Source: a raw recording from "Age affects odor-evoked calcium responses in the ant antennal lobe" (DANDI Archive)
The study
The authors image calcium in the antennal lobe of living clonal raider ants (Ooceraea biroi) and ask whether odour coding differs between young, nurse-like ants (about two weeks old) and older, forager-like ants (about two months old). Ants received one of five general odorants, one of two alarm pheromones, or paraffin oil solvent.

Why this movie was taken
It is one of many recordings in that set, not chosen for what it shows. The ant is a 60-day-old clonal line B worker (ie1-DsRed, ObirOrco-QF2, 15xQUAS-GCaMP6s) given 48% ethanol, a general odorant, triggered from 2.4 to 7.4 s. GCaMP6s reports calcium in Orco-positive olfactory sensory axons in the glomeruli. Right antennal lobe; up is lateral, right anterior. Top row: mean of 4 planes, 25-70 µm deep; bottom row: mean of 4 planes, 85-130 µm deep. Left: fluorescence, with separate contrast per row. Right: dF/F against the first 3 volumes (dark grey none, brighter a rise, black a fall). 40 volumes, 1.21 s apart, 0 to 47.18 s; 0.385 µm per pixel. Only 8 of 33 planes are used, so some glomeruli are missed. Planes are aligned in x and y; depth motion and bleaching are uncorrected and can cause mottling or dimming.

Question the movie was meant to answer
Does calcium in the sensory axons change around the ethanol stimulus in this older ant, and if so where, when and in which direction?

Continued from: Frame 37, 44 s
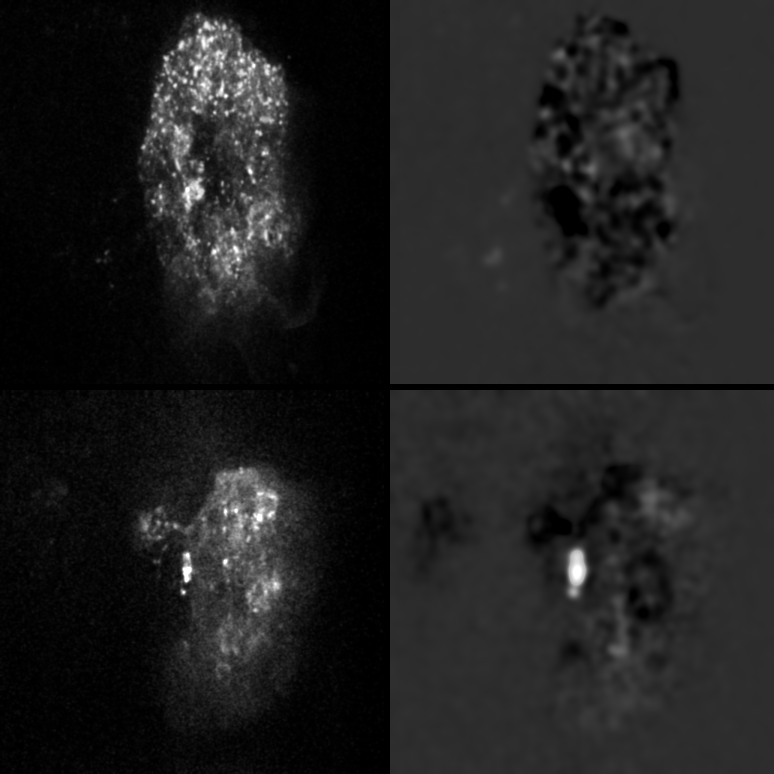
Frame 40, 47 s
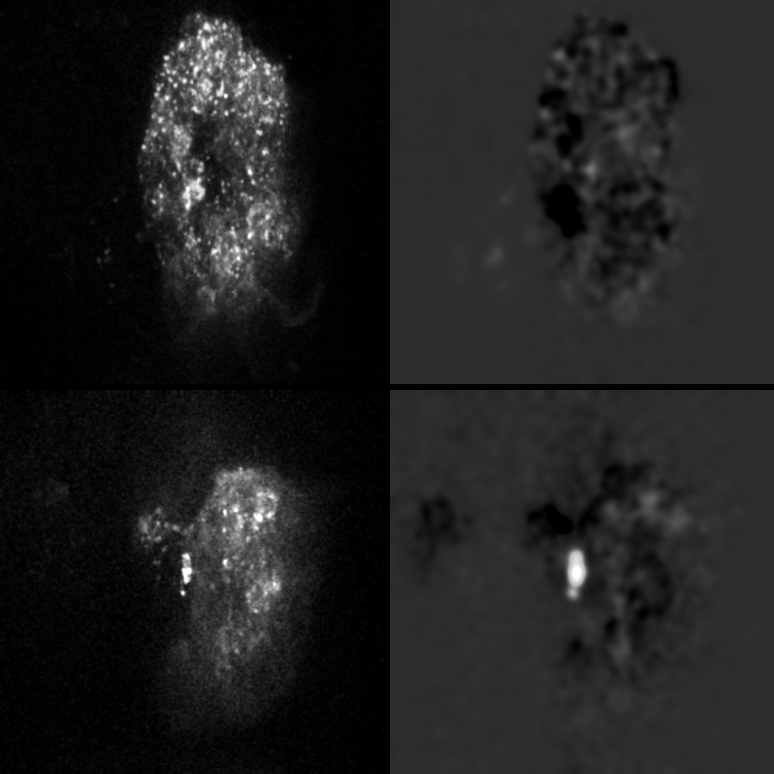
The ant's brain has probably almost settled near its pre-odour position, with only small depth shifts and no new calcium event. The shallow mottling softens a little to 46 s and partly returns at 47 s, while the curved structure beyond the anteromedial edge shows almost no margins in the dF/F. In the deep planes, the separate posterior glomerulus breaks from a ring into puncta again, so realignment there is incomplete.

The shallow posterior patch stays near 60% of its starting fluorescence and the deep posterior column near three times its own. Bleaching alone would not confine dimming to one patch, or brighten a column. Because the shallow lobe is now close to its starting position, a whole-brain depth offset fits poorly. Lasting calcium changes or a slow local shift of posterior tissue could explain both, and this recording cannot separate them.

About 40 s after odour offset, one change still has the timing of an ethanol response: the deep anterolateral terminals began to brighten during the pulse, kept their rise through several jolts and are now about 20% above baseline. That makes a response in these sensory axons probable rather than proven. A brief, weak or unsampled response elsewhere could still have been missed.

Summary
Orco-positive sensory neurons carry odour signals from the antenna to glomeruli, where spikes open presynaptic calcium channels and GCaMP6s reports the influx. These axons were near baseline at 0 s and through about 3.6 s, after the 2.4 s ethanol trigger. By 4.8 s, rises and falls were interleaved at both depths as different terminals came into view, so the brain had probably shifted in depth. It moved again around 13 s, rocked at 17-23 s and jolted at 24 s and 38 s, each jolt followed by slower easing back. Muscle pull and tissue relaxation could explain this, but neither was visible.

Three sites did not simply follow the motion. Deep anterolateral terminals brightened from 6.0 s, by about 30% at 9.7 s, and stayed raised. A deep posterior column appeared at 13 s and grew to about three times its starting fluorescence by 36 s. A shallow posterior patch dimmed smoothly from about 6 s to about 60%. The last two then held level to 47 s, although the shallow lobe was nearly back at its starting position.

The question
Probably yes, at one site and upward: axons at the anterolateral end of the deep main cluster. Their rise began inside the 2.4-7.4 s pulse, was absent at the 4.8 s jolt, grew in place while the brain held still, and was not created or removed by later jolts. It reached about 40% near 25-32 s and was still about 20% at 47 s. In a second ethanol recording of this ant, nearby deep anterolateral terminals also rose by about 20% from roughly 6-7 s; a recording with the alarm pheromone 4-methyl-3-heptanol showed no such rise there, but responses in other deep glomeruli that also outlasted the odour. Slow depth drift is not excluded, and no solvent recording was examined.

The broad changes at 4.8 s and the anterior-edge and core patches are motion. The column began about 6 s after odour offset, which fits poorly with direct receptor drive. The patch began to dim during the pulse but fell slowly for about 30 s; in the second ethanol recording this region stayed nearly flat and the column's region dimmed. Neither is therefore a repeatable ethanol response. The clearest responder in that second recording, a shallow lateral glomerulus, stayed near baseline here, perhaps because different depths were sampled.

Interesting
1. The deep anterolateral rise long outlasts the odour. Persistent odour, slow calcium clearance or continued firing could sustain it. Confidence that it is calcium is moderate, that ethanol caused it lower. Full-depth registration and repeated ethanol and solvent trials would test it.

2. The deep posterior column is absent at 0 s but three times brighter at 36 and 47 s, with the same puncta strengthening in place. It dimmed briefly when the brain was displaced, so position affects it, yet it was brightest near the starting position. Lasting calcium entry, perhaps spontaneous or from axon damage, is plausible. However, the shallow patch dimmed, faint fibres farther posterior faded to about a third, and faint points appeared behind the shallow lobe, so slow drift or tilt of posterior tissue could link them all. Registering each site through depth against the ie1-DsRed signal, if it labels this tissue, would separate these.

3. The brain jolts quickly and eases back slowly, around 24-28 s and 38-44 s. It also moved within about 4 s of the trigger in both ethanol recordings of this ant, but not abruptly during the alarm-pheromone pulse, so ethanol or its airflow might provoke movement. Confidence is fairly high for motion, low for source. Faster imaging with body video, over odour and solvent trials, would test this.

